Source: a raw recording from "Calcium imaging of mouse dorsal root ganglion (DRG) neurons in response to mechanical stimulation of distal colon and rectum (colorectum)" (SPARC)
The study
The authors remove mouse colorectum with its spinal nerves and dorsal root ganglia (DRGs, T12 to S1), keep them in 32–34°C Krebs solution, stimulate the colorectum mechanically and then chemically, and image which DRG neurons respond and where they lie.

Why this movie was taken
It is one of many recordings, made to map colorectal neurons across ganglia; it was not chosen for what it shows and may be uneventful. It films the L5 DRG of a male mouse (25.8 weeks, saline group). VGLUT2 sensory neurons express GCaMP6f, brighter when calcium rises. The file name suggests graded distension (15 to 60 mmHg steps); onset times are not recorded. Only a small share of a ganglion's neurons serve the colon. Widefield, 175 frames over about 35 s (timed from this mouse's other recordings), one frame in 12 kept, so brief events can be missed. Scale not recorded. Top: fluorescence, reduced in size. Bottom: same field, aligned, each spot's rise over baseline relative to its surroundings (black none, white 5%), lightly smoothed; it hides field-wide changes, and focus shifts, movement or debris can light it up. Rings or crescents during shifts are probably dust.

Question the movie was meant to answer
Do any neurons in this ganglion change their calcium signal during the recording, and if so which, when and how?

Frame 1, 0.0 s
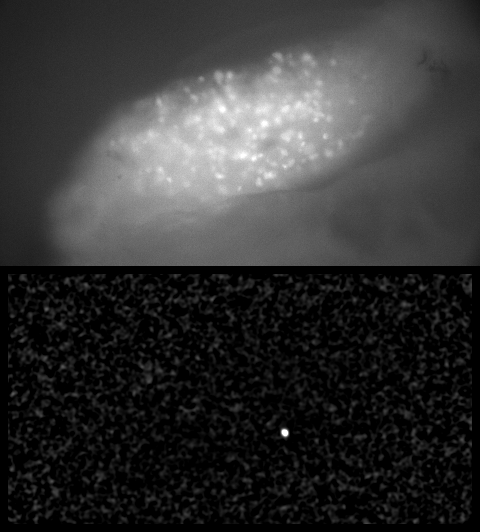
The L5 dorsal root ganglion is a swelling of the dorsal root, just before it joins the spinal nerve, packed with sensory cell bodies. Here the VGLUT2 neurons appear as a dense field of GCaMP6f-bright somata that gives way to paler, soma-poor tissue at both ends, probably root on one side and spinal nerve on the other. Each neuron sends one axon branch to the periphery and another to the spinal cord. Stretch of the colorectal wall opens mechanically gated channels in the endings of colonic afferents. If spikes then reach the soma, voltage-gated calcium channels open and GCaMP6f brightens. In mice, distal colonic afferents concentrate in L6, with far fewer in S1 and T13–L1 and only a scatter in L5 (PMC11263295). A similar preparation found just 7 of 791 colorectal afferents in L5, all with high distension thresholds (PMC6513768), so graded distension would be expected to recruit only isolated cells here.

Resting brightness does not report activity, because it also depends on indicator expression, depth and focus. Against its own baseline, one compact, soma-sized spot is already raised at the start, near the ganglion's lower margin and overlying a bright cell body. That neuron probably has high calcium now, either from spontaneous firing or from a stimulus already under way; with the onset unknown, the frame cannot say which. A very faint patch toward the opposite margin barely exceeds noise. The other neurons show no clear local rise.

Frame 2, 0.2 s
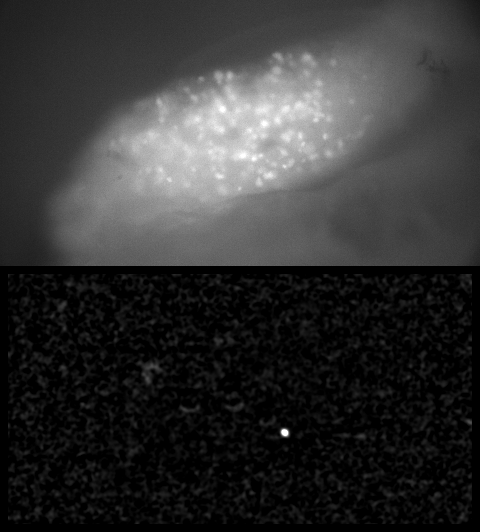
The same single neuron near the lower margin keeps its calcium high, with its spot unchanged in place and size. The spot is at or near the display's 5% ceiling, so a further rise or a small decline could be hidden. Persistence over a labelled 0.2 s adds little: even after a brief burst, GCaMP6f and the calcium in a large sensory soma take at least a few tenths of a second to fall. Continued firing and the tail of an earlier burst therefore both remain possible.

No second neuron is convincingly recruited. The faint patch near the opposite margin stands out slightly more, but it is irregular and dim, unlike the compact soma, so slight tissue movement or defocus is at least as likely as weak activity. The new thin crescents within the ganglion are probably dust offset by a small shift, not cells responding. So far the signal is confined to one cell, with nothing tying it to colonic stretch.

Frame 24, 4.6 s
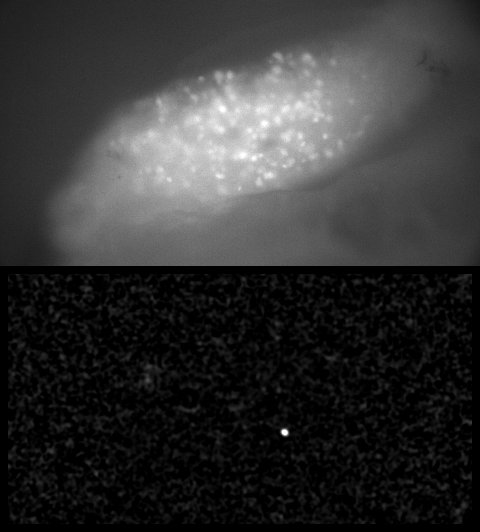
The same single neuron near the lower margin keeps its calcium raised for more than four seconds, but begins to lower it toward the end, and no other soma has clearly joined it. The activity map stays at its ceiling, whereas the soma's own fluorescence, compared with the tissue around it, is nearly flat to about 3.6 s and then falls by roughly 2% by 4.6 s. A single brief burst before the recording is an unlikely explanation for the plateau, since GCaMP6f in DRG somata usually returns to baseline within 1–2 s (PMC6513768). Repeated firing with ongoing calcium entry is probably the cause, and the late drop suggests that it is starting to slow, although slow clearance of a large calcium load could also shape the signal.

The faint patch near the opposite margin persists in the same place, so it is not random noise. It stays diffuse and fluctuates without a clear onset, fitting slow focus drift or weak, out-of-focus fluorescence better than a discrete response. Neither signal shows a step that could be matched to distension.

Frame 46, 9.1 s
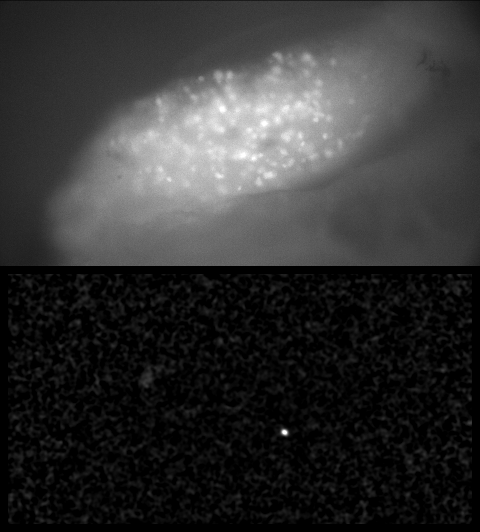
The active neuron near the lower margin continues to clear its calcium, slowly and unevenly. Its spot stays fixed on the same soma and shrinks, and the soma's fluorescence falls by about 3–4% relative to the surrounding tissue over these four and a half seconds. The fall is not smooth: it pauses or reverses slightly near 5.6 s and again near 8 s, by about 1%, barely above the measurement noise. Indicator unbinding alone would take only 1–2 s in DRG somata (PMC6513768), so such a drawn-out, ragged decline fits firing that is becoming sparser while membrane pumps, the endoplasmic reticulum and mitochondria remove the load. Neighbouring bright somata do not fade with it, so focus drift or general bleaching is a poor explanation.

No other soma joins it. The patch near the opposite margin brightens slightly, fades and returns within its earlier flicker, never condensing into a cell-sized spot, so it still does not count as a response. One neuron winding down gives no sign of distension-driven recruitment.

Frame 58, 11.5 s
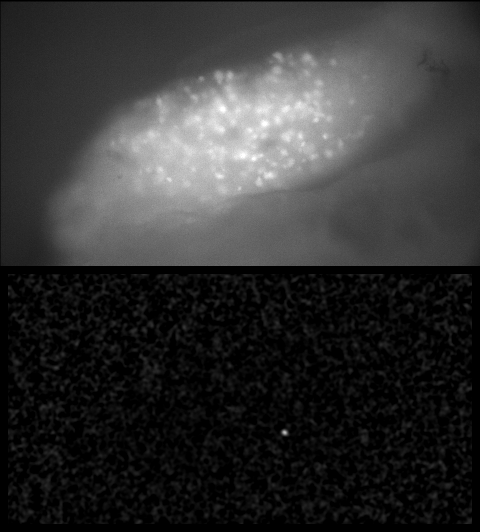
The active neuron near the lower margin is now clearly lowering its calcium: its spot not only shrinks but dims below the display ceiling by about 10.3 s, supporting the decline inferred earlier. The fall runs from the start of the interval to about 11.3 s, when it levels off. GCaMP6f releases calcium faster than the whole decline since 4 s, so the pace probably reflects the soma itself, with firing tapering off or stopped while pumps and organelles clear a large load. Some signal remains, about a quarter of its starting level, so the cell has probably not returned to rest.

The diffuse patch near the opposite margin also fades toward noise. A faint fleck beside the active neuron at about 10.7–11.1 s is too weak and brief to count as a second cell. The ganglion as a whole shifts slightly at about 11.4 s, at the end of the neuron's fall and therefore not its cause. No other soma shows a convincing rise, so the ganglion is becoming quieter, with no sign of newly recruited afferents.

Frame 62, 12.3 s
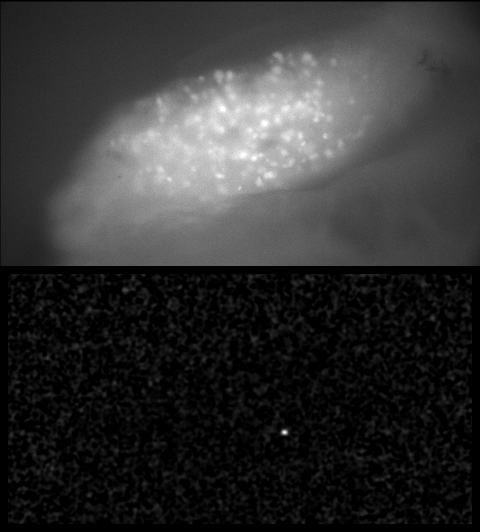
The active neuron near the lower margin has stopped losing calcium and may have regained a little. Its spot stays moderately bright until about 11.9 s, then the centre brightens by 12.1 s and again by 12.3 s. Passive clearance alone would only continue downward, so if this small rebound is real, the soma probably fired again and admitted more calcium. That would favour a cell firing at an uneven rate over one that had simply stopped. The tissue has been slightly displaced since about 11.4 s, some 0.7 s before the rebound. The displacement could create a small optical change, or it could come from a pull by the attached colorectum that also excited the cell; this interval cannot tell.

The diffuse patch near the opposite margin has sunk into the noise while the neuron held its signal, so the two do not vary together as they seemed to earlier. No other soma shows a convincing rise, and no stimulus marks itself clearly.

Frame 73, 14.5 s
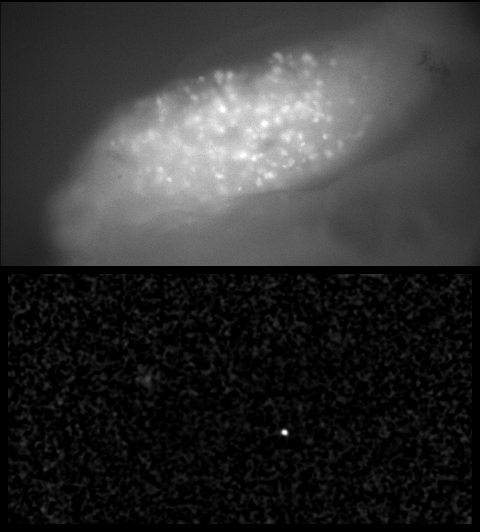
The active neuron near the lower margin has raised its calcium again, so the small rebound in the last note was real. Its spot is larger and back at the display ceiling by 12.7 s, then stays compact and round, sagging slightly by 14.5 s. The soma's fluorescence regains about 4–5%, less than half of what it had lost since the start. The rise takes under a second and holds for nearly two, which fits renewed spiking that reopens voltage-gated calcium channels and then continues often enough for entry nearly to balance clearance. My earlier picture of a cell winding down is therefore better read as a lull in uneven firing. Refocusing is less likely, since neighbouring bright somata do not rise with it.

The diffuse patch toward the opposite margin returns faintly from about 13.7 s, roughly a second after the neuron, and remains without a cell-like outline. No other soma is convincingly recruited. The rise began less than a second after the tissue shifted at 11.4 s and the shift persists, so a mechanical stimulus is possible, but one cell resuming once could equally be spontaneous activity.

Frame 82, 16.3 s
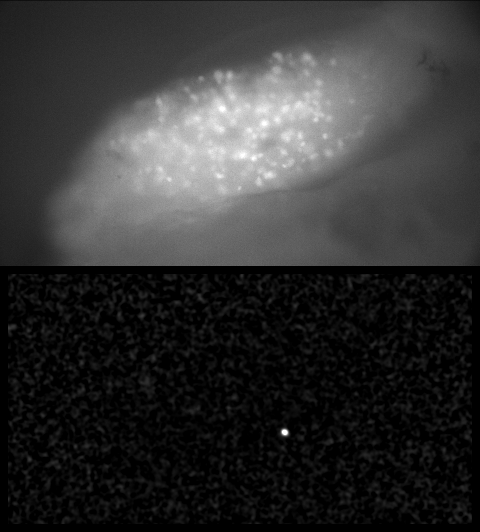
The active neuron near the lower margin raises its calcium in a second step. After sagging until about 14.9 s, its fluorescence jumps by nearly 3% by 15.3 s and then climbs a little further to 16.3 s, while its spot broadens on the same soma at the display ceiling. Calcium entry is again outpacing removal, probably because the cell has fired another burst or is firing faster. Two rises about three seconds apart, each held rather than decaying away within the 1–2 s typical of GCaMP6f in DRG somata (PMC6513768), support repeated spiking at a changing rate. Individual spikes cannot be read from this signal.

The tissue has stayed displaced since 11.4 s without moving again at 15 s, so this second step has no mechanical event of its own in the field. The diffuse patch toward the opposite margin fades almost into noise by 16.1 s while the neuron's signal grows, further evidence that the two do not share one drive. No other soma is recruited, and the neuron's origin in the colon is not shown.

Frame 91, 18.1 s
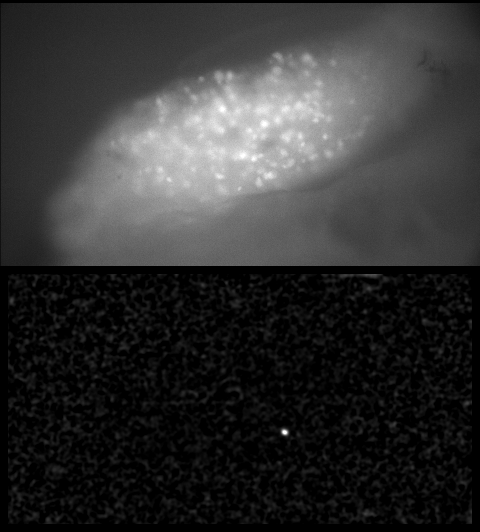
The active neuron near the lower margin reaches its renewed peak at about 16.5 s and then begins to lose calcium. Its spot remains at the display ceiling at first, but the soma's fluorescence falls by about 4% between 16.5 and 18.1 s, and the spot visibly shrinks. Entry no longer keeps up with removal, most simply because firing is slowing.

The tissue slips back at about 16.3 s, close to the moment the decline begins, after being displaced for about 4.9 s. A displacement of that length resembles the 5 s distension steps used in a similar preparation (PMC6513768), so the end of a pull on the colorectum is one possible reason for the cell to slow. The tissue is displaced again from about 17.8 s, with faint crescents by 18.1 s, but the decline is already under way, so this second movement did not start it.

The diffuse patch toward the opposite margin drops into the noise by about 17.5 s. No other soma is recruited as the tissue moves.

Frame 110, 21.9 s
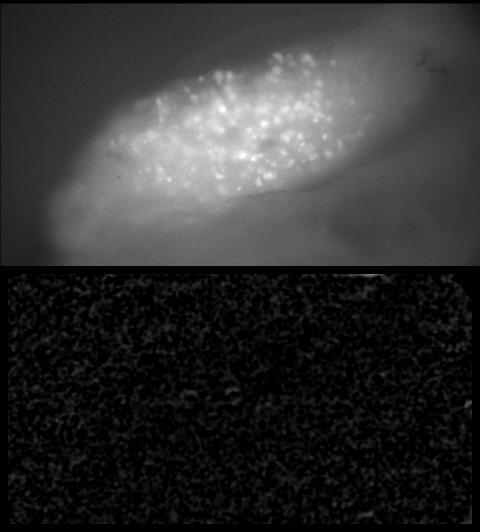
The active neuron near the lower margin goes on clearing its calcium and falls almost quiet for the first time in the recording. Its spot is still bright at 18.7 s, drops below the display ceiling by 19.3 s, is faint at 20.7 s, and is close to noise by 21.9 s, without a rebound at the sampled times. Counted from the peak near 16.5 s, the fall has taken about five seconds, slower than the 1–2 s in which GCaMP6f usually recovers in DRG somata (PMC6513768). Firing therefore probably tapered and then stopped while pumps and organelles removed the accumulated load, although slow clearance by this soma could give the same curve. The earlier dip around 12 s was only partial; this one is nearly complete.

The tissue stays displaced throughout, but the fall had begun before this displacement and neighbouring somata stay visible, so movement does not explain it. If the displacement marks a pull on the colorectum, the cell is falling silent during it, the opposite of a simple stretch response.

No other neuron rises as this one stops.

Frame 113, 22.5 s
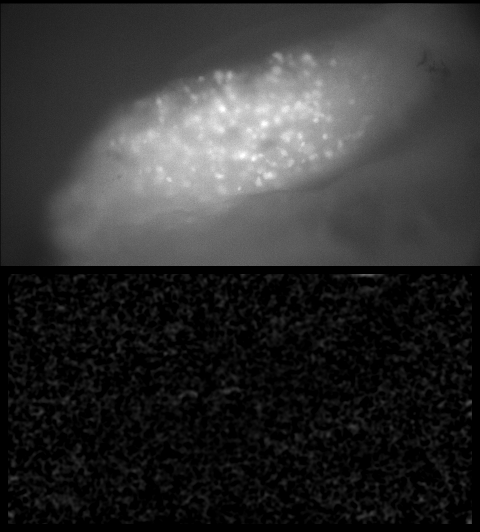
The neuron near the lower margin stays quiet, and the whole ganglion now shows no locally active soma. No compact spot returns at its position in any sampled frame from 21.9 to 22.5 s. GCaMP6f brightens within a few tenths of a second of a strong burst, so a substantial restart of firing should have begun to show. The earlier lull near 12 s was cut short by a rebound while calcium was still clearly raised, whereas this time only about 1% of extra fluorescence is left and it stays down, which supports a real pause in firing. Occasional single spikes could be missed.

The dust-like crescents persist, so the tissue is still displaced, and from about 22.3 s the whole field begins to dim. That dimming also affects tissue without somata, so it is not a fall in neuronal calcium. Six tenths of a second of silence cannot separate the end of a stimulus from a gap in spontaneous firing.

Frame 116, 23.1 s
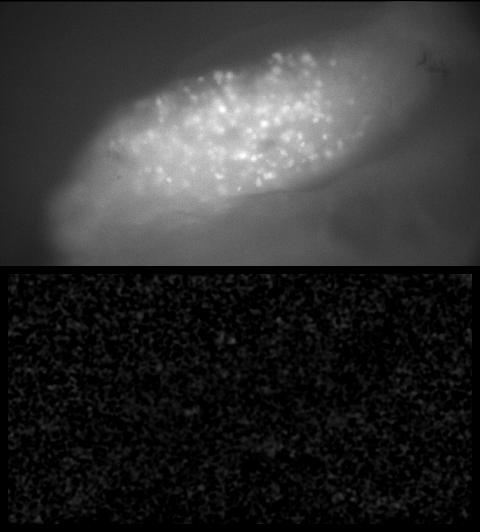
The ganglion stays quiet, with no convincing restart of the neuron near the lower margin and no other soma recruited. The main event is mechanical: the displaced tissue returns at about 22.6 s, after 4.8 s. The earlier displacement from 11.4 to 16.3 s lasted almost exactly as long, and two such holds match the 5 s distension steps used in a similar preparation (PMC6513768). They probably record the colorectum being distended and tugging on the ganglion, although no pressure was recorded. If so, the neuron rose during the first of these two holds and fell silent during the second.

From 22.7 s a weak, diffuse glow appears over the bright somata along the lower margin, slightly clearer at 22.9 s and fainter by 23.1 s. At the same time the ganglion's overall fluorescence is down by about 2%, with more dimming in the tissue beside it. That uneven, field-wide change also reaches soma-free tissue, so it would give such a glow without any calcium rise. Strong renewed firing would have built a compact, growing spot, as this soma did around 12.5 s.

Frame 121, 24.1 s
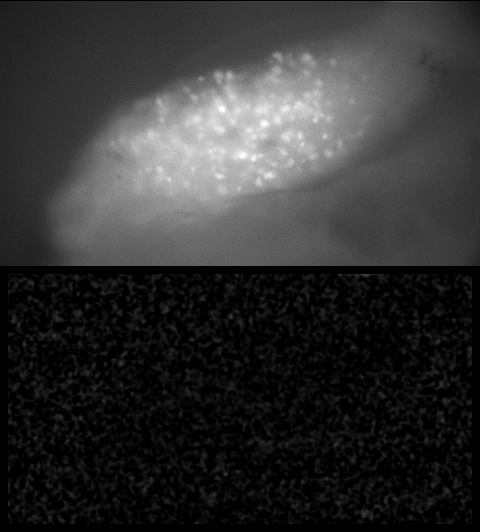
The ganglion remains quiet: the previously active neuron near the lower margin does not restart, and no other soma is recruited. The weak glow over the somata along that margin spreads into a faint band by about 23.5 s, then fades almost into noise by 24.1 s without condensing into a cell-sized spot. A similarly faint band comes and goes near the opposite margin between 23.5 and 23.9 s. Both appear while the whole field is about 2% dimmer, soma-free tissue included, and go as it recovers from about 23.9 s. An uneven change in light or focus therefore explains them better than firing.

The neuron's calcium has now stayed in or near the noise for a little over two seconds, long enough for GCaMP6f to reveal a substantial burst, though isolated spikes could still pass unseen. The tissue is in its undisplaced position here, so if the displacements mark distension, this is a rest between steps and the cell is silent in it.

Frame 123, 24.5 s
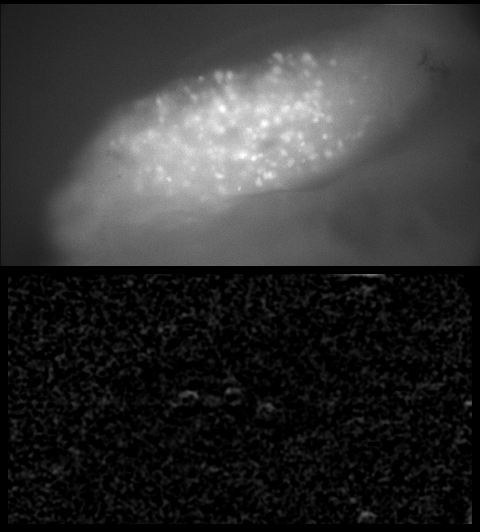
The ganglion stays quiet while the tissue is displaced again: the previously active neuron near the lower margin does not restart, and no other soma has risen yet. Thin crescents return together in the ganglion's interior at 24.3 s and sharpen by 24.5 s. Several arcs with dark centres appearing at once fit dust offset by movement, whereas a firing neuron would fill a compact spot over its own soma.

This displacement starts about 6.5 s after the previous one, which itself started about 6.4 s after the one at 11.4 s, and it is larger. A regular series of growing pulls is what stepped distension of the attached colorectum would produce, so a new pressure step is now the leading explanation, though it remains an inference. The first 0.2–0.3 s of it bring no neuronal response.

The neuron was also silent between these displacements, when the tissue had moved back. That strengthens the view that its calcium really fell around 17–22 s, rather than the cell merely being displaced.

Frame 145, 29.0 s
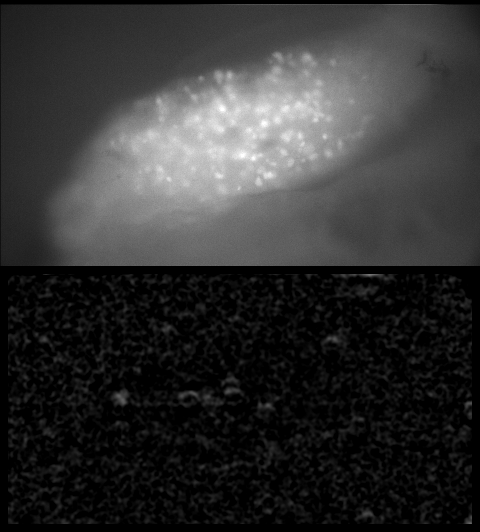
A second neuron may now be raising its calcium, at the end of the soma field away from the first one. A soma-sized but soft-edged spot is barely visible at 25.3 s, rises mostly between 25.7 and 26.1 s, and then stays near 2% of local fluorescence to 29.0 s. A rise in under a second followed by a plateau of three seconds fits repeated firing better than one burst, because GCaMP6f usually recovers within 1–2 s in DRG somata (PMC6513768). A much fainter patch in mid-ganglion also strengthens at about 26 s, but it lies between dust crescents and cannot be read reliably.

The spot appears one to two seconds into the tissue displacement that began at 24.2 s, and the crescents strengthen at about 25.2 s, just before it. If that displacement is a distension step, a late response is possible. Local refocusing as the tissue settles is an equally good explanation, since the spot lacks an obvious bright soma and lies close to a faint straight line, probably a camera artefact.

The first neuron stays silent through this larger displacement, about seven seconds after it stopped.

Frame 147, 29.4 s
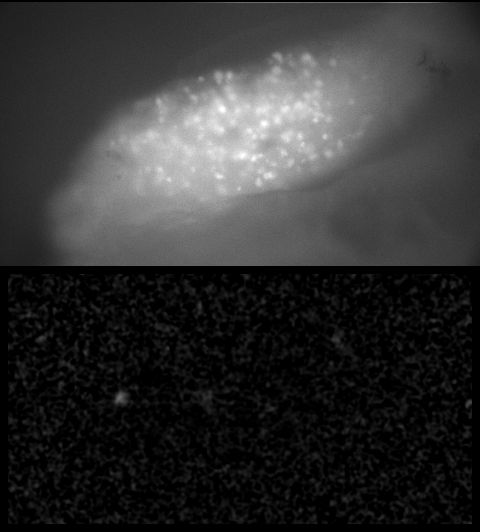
The possible second neuron, at the end of the soma field away from the first, keeps its raised signal while the tissue moves back, which strengthens the case that it is a real calcium rise. The dust-like crescents weaken by 29.2 s and are gone by 29.4 s, yet this spot stays in place and becomes rounder and more compact. A signal made by the displacement alone should have faded with them. Repeated firing at a low rate, with calcium entry balancing removal, is now the more likely explanation, although lasting local refocusing or debris stuck to the tissue is not excluded.

The displacement lasted about five seconds, like the two before it. If it was a distension step, the cell began late in it and has not switched off with it, at least over the first few tenths of a second, which is too short to judge.

A diffuse patch in mid-ganglion is weak but stays visible now that the crescents beside it have gone. The first neuron is still silent, so any activity now rests with different cells.

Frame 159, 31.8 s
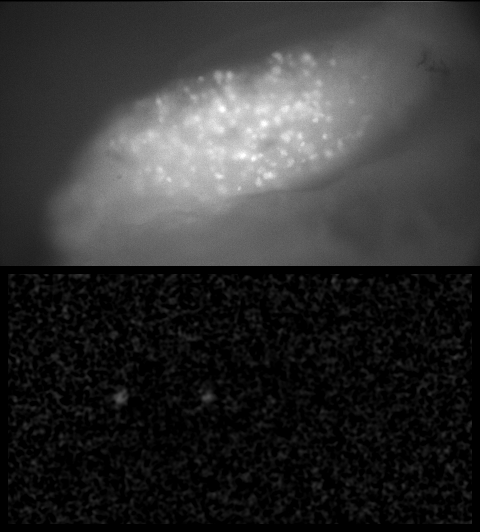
A third candidate neuron, in mid-ganglion, probably raises its calcium further while the second, at the end of the soma field, holds its own. The mid-ganglion patch, faint since about 26 s, tightens into a soma-sized spot by 29.8 s. It is clearest around 30.6–31.0 s, at roughly 1.5% of local fluorescence, and then levels off or weakens slightly. The second cell's spot stays in place at about 2%, with no change beyond its fluctuations.

Both signals sit well below the display ceiling, have soft edges as out-of-focus somata would, and last for seconds, which fits low-rate firing in deeper cells. The mid-ganglion spot strengthens just as the tissue returns from its displacement. That could be a response to the change, or simply a patch that is no longer overlaid by crescents. The two candidates first appeared at nearly the same time, lie level with each other near the suspected camera line, and have no obvious matching bright soma, so a shared optical cause remains possible. The lower-margin neuron stays silent.

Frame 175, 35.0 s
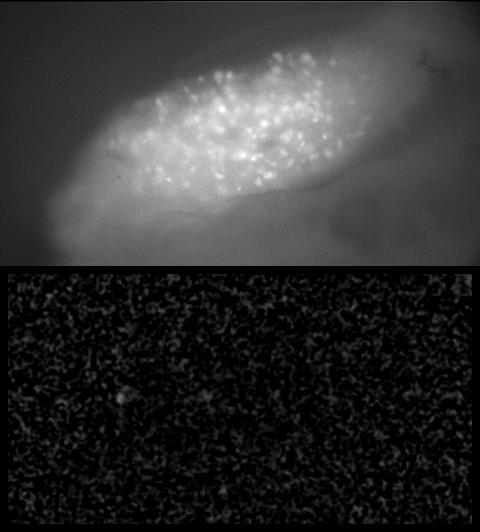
The third candidate neuron, in mid-ganglion, probably loses a little calcium while the second, at the end of the soma field, keeps its own raised to the end of the recording. The mid-ganglion spot holds until about 32.8 s, then weakens by roughly a quarter and settles, still above its surroundings at 35.0 s. The second cell's spot changes shape slightly but shows no sustained fall. The last frame is noisier and adds little. Firing that slows a little in one cell and continues in the other would fit, but the difference is too small to rule out a shared optical cause, local refocusing or debris. Both have now outlasted the displacement that ended at 29.3 s by more than five seconds, longer than the indicator alone would hold, so they do not follow it closely.

The lower-margin neuron has not restarted in about 13 s. This ganglion therefore shows one convincing active neuron, with a partial lull, a two-step recovery and then a stop, and two weak late candidates. The regular tissue displacements suggest when distension steps occurred, but no cell's calcium tracks them, so none can be called colonic.

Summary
The L5 ganglion holds the cell bodies of sensory neurons that carry signals from peripheral tissue to the spinal cord. When spikes reach a soma, voltage-gated calcium channels open and GCaMP6f brightens; pumps and organelles then remove the calcium. In this movie nearly all VGLUT2 neurons stayed without a clear local change. One near the lower margin was already raised at 0.0 s, with fluorescence about 14–15% above its later quiet level. It declined unevenly from about 4 s to about 4% at 11.3–11.7 s, rose to about 8% by 12.9 s and in a second step from 15 s to about 12% at 16.5 s, then fell to near noise by 21.9 s. It did not restart by 35.0 s. Its plateau and stepwise recovery fit repeated firing at an uneven rate, although spikes were not measured. Two weak, soft-edged late candidates followed: one at the end of the soma field, rising at 25.3–26.1 s to about 2% and lasting to the end, and one in mid-ganglion, faint from about 26 s, clearest near 31 s at about 1.5% and still present at 35.0 s. The tissue was displaced three times for about 5 s each (11.4–16.3, 17.8–22.6 and 24.2–29.3 s), with a smaller shift near 5 s. The whole field dimmed unevenly from about 22.3 to 24.2 s, soma-free tissue included, which was not calcium.

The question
The movie answers this partly. One neuron clearly changed its calcium, while 79 other bright spots stayed within about 1%, so bleaching, focus and movement do not explain it. The two late candidates outlast the displacement that ended at 29.3 s but lack an obvious bright soma and remain uncertain. Stimulus times were not recorded, yet this ganglion's other distension recording moves at almost the same times and its shear recording does not. The displacements therefore probably mark distension steps, which lasted 5 s in a similar preparation (PMC6513768). On that reading, the first neuron was active before any step, fell through the first probable one near 5 s, recovered within the second, fell through the third and was silent in the fourth and largest. This argues against simple coding of graded distension and favours spontaneous or irregular firing. The end-of-field candidate began one to two seconds into the last step and did not stop with it. Colonic origin remains unproven for all three; in similar work under 1% of colorectal afferents lay in L5, all of them high-threshold (PMC6513768).

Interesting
1. The lower-margin neuron partially lost calcium, regained it in two steps, then fell silent. It may fire in episodes of its own, or its ending may have responded to one stretch and then adapted. I am confident of the calcium pattern, not its cause. Recording before, during and after timed distension, with spikes recorded from its axon, would separate these.

2. Its final calcium fall took about five seconds, slower than the 1–2 s in which GCaMP6f usually recovers in DRG somata (PMC6513768). Firing may have tapered, or the soma may clear large loads slowly. I am fairly sure of the slowness. Comparing decay after evoked spike trains, with and without blocking mitochondrial uptake, would test this.

3. The neuron's recovery began about 0.7 s after one displacement and its final fall began close to that displacement's end, while two later displacements evoked nothing in it. The late candidates arose during the largest displacement. Distension could link these, but coincidence and local refocusing are equally plausible and my confidence is low. Synchronised pressure recording, sham movements and repeated trials would test it; retrograde colonic tracing would show whether these cells innervate the colon.

